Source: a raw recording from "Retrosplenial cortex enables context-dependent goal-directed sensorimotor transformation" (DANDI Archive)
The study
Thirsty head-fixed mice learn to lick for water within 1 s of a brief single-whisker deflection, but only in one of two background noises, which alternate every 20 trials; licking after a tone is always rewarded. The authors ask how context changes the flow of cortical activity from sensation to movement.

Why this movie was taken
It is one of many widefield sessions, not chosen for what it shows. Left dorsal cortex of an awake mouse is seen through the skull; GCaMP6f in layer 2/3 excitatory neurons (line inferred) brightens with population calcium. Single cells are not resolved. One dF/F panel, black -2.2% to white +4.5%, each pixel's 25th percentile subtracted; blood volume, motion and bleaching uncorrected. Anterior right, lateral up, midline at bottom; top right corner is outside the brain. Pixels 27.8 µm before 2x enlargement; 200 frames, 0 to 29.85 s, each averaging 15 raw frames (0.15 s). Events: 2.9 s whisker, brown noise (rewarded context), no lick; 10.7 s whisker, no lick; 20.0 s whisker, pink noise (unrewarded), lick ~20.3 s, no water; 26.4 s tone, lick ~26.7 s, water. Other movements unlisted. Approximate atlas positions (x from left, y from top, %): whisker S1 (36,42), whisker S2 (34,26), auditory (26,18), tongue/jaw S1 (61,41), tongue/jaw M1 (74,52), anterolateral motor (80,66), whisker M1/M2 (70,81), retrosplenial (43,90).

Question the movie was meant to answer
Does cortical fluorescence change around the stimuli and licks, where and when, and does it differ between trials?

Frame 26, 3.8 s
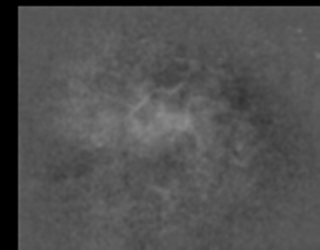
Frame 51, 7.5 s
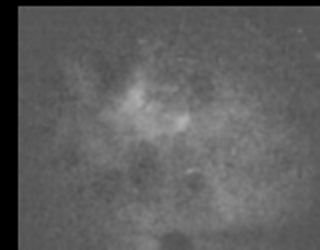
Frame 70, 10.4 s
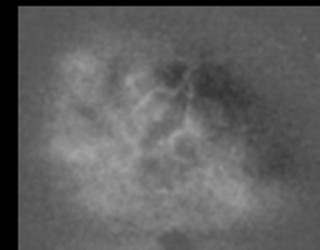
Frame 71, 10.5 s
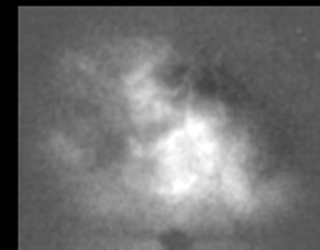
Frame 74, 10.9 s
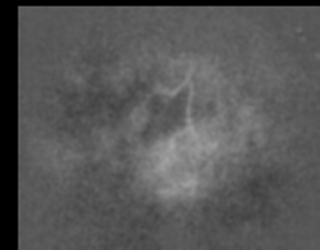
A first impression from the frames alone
Several large rises begin 0.2–0.6 s before the listed stimulus: anticipation, a hidden cue, or a clock offset. In the frames and notes, rises start at 2.7 s (deflection 2.9 s), by 10.5 s (deflection 10.7 s) and at 25.8 s (tone 26.4 s). Only the 20.0 s deflection is followed rather than preceded by its rise. The first two leads are both about 0.2 s. Large limb bursts are few in this movie (about 3.1, 8.1, 10.5, 12.2, 20.4, 26.1–26.6 s), so this clustering before events deserves a test, although chance remains possible. Inference: the mouse may expect a trial or detect an unlisted cue, trial onset could depend on behaviour, or event times may lag the imaging clock. A constant offset would also shift the 20.0 s trial and would not by itself explain the 0.6 s lead before the tone.

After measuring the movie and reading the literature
Pre-stimulus cortical bursts are probably chance timing
In one 30-second recording from one mouse, large waves of cortical activity clearly began before two of four task stimuli, but similar waves occur at other times, the coincidence does not beat chance once all regions are considered, and 11 events in four other calcium clips show no consistent lead.

Not possible here, and needed for a firm answer: session-wide averages including catch trials, raw camera and stimulus pulses, and video of the mouse. The conclusion covers five calcium clips.

The first reader saw large rises over limb and frontal cortex starting before three of four stimuli and suggested expectation, a hidden cue or a timing error. The lead is clear in 2 of 4 events. Before the 10.7 s deflection limb cortex jumps from 0.84 to 4.02% in the frame that ends before the stimulus. Before the tone a burst starts around 25.4-25.8 s, peaks at 26.1 s and dips; a second, larger one starts with the tone. At 2.9 s only frontal areas rise about a frame early, within the blur of averaging. At 20.0 s there is no lead. Image shift, saturation and repeated frames do not explain this.

Does this beat chance? Some tests suggest it: uncorrected p reaches 0.011 in anterolateral motor cortex and 0.043 in limb cortex. Corrected over nine regions, p is 0.069-0.239 in five windows. The clip holds 11 fast limb rises in 30 s, and counting those before events gives p = 0.15-0.89. This clip would miss most modest effects (29% power for 1%).

The other four clips are more telling. Over 11 events no region shows a lead after correction (p = 0.34-0.73), although a 1% lead in every event would be seen 99% of the time. Limb steps are still positive in 8 of 11, so a small or occasional effect stays open.

A constant clock error would also move the 20.0 s response and the second tone burst, and the same mouse's other session follows its listed times. Waiting-based expectation predicts stronger leads after longer waits; here the longest wait has none, with only three intervals. Trials start after 2-5 s without licking, so the bursts are unlikely to be licks; other movement does not block a trial.

The best account is ongoing bursts that fell by chance before some trials. Bursts at 8.1 and 12 s resemble the 10.5 s one (r = 0.79, 0.84), but so do those of the licked trial (0.85-0.87), so shape does not settle the cause. A link to movement is inference, supported by known movement-related activity. The paper reports pre-stimulus face movement and correlations and subtracts the 250 ms before each stimulus; I found no report of bursts before stimuli. Blood signals are uncorrected and the GFP control also rises after both licked trials.

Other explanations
- Anticipation of the next trial, about 11%. For: 6-10 s intervals let timing be partly guessed; the near-threshold tests above. Against: no consistent lead in 11 other events; leads do not grow with waiting (n = 3). Deciding test not possible here: session-wide averages with catch trials and video.
- Constant clock offset (events listed late), about 3%. Against: the 20.0 s limb rise starts in the 20.10 s frame, the second tone burst starts at the listed time, and the same mouse's other session rises from 3.00 and 15.45 s after events at 2.9 and 15.3 s. Across the other four clips 9 of 12 nearest limb onsets fall 0 to +0.25 s from the listed event. Per-trial jitter needs the raw pulses, which were unavailable.
- Hidden sound or light cue, about 2%. Leads differ (0.1-0.2 s, and 0.6-1.0 s), none at 20.0 s. Not testable without sound or light records.
- Behaviour-dependent trial start as the cause, about 2%. The no-lick rule is real but gives no reason for a burst.
- Movement shift, blood or light, about 4%. Corner edges are quiet before events, but vessels brighten in the same frames, and the GFP clip rises about 1-2% after 2 of 2 licked trials, so part of the burst size may not be calcium.
- Processing, as the source of the lead: unlikely. The subtracted 25th percentile is one constant per pixel. Averaging 15 raw frames blurs time by up to 0.15 s and could create the marginal 2.9 s lead, but the 10.50 s frame ends at 10.65 s, before the 10.7 s event unless rounding is at its limit, and the tone lead is several frames. The excerpt matters more: four events in 30 s invite chance coincidences.

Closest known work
- Nearest opened: PMC9671502, widefield calcium in mice; motor-cortex activation begins about 2 s before spontaneous limb movement, and limb movements are decodable beforehand. Same: uncued limb/motor activity. Differs: self-initiated lever pulls with tracked limbs. Left as new here: nothing established; only an uncorrected hint of timing before trials.
- PMC8324299 (opened): widespread movement-related activity over dorsal cortex; its discussion mentions fidgeting, postural adjustment and spontaneous movements. Differs: visual wheel task.
- PMC8186564 (opened): widefield test of temporal expectation, which modulates motor-cortex responses to evidence. Differs: continuous visual stimulus, thousands of trials.
- PMC13313688 (source, opened): pre-stimulus face movement and correlations, not burst timing.
- PMC7758730 (not opened; abstract): global cortical state linked to engagement in mice.

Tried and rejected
- Constant clock offset: rejected from the 20.0 s trial, the second tone burst and the same-mouse session.
- Frame shift, saturation, repeated frames: not found before events.
- Waiting-time dependence: opposite to prediction, n = 3.
- Pooling all 15 GCaMP events: no region-corrected lead (p = 0.21-0.41); limb p = 0.060-0.24.
- Burst-shape match as evidence for spontaneity: weakened, because licked-trial bursts match equally well.
- Sensitivity check: the injected events were regularly spaced and a false-positive rate of 1-2% suggests the test is conservative there; an effect limited to some events or below 0.5% would be missed.
- Not possible here: raw frames, pulse records, video, session averages.

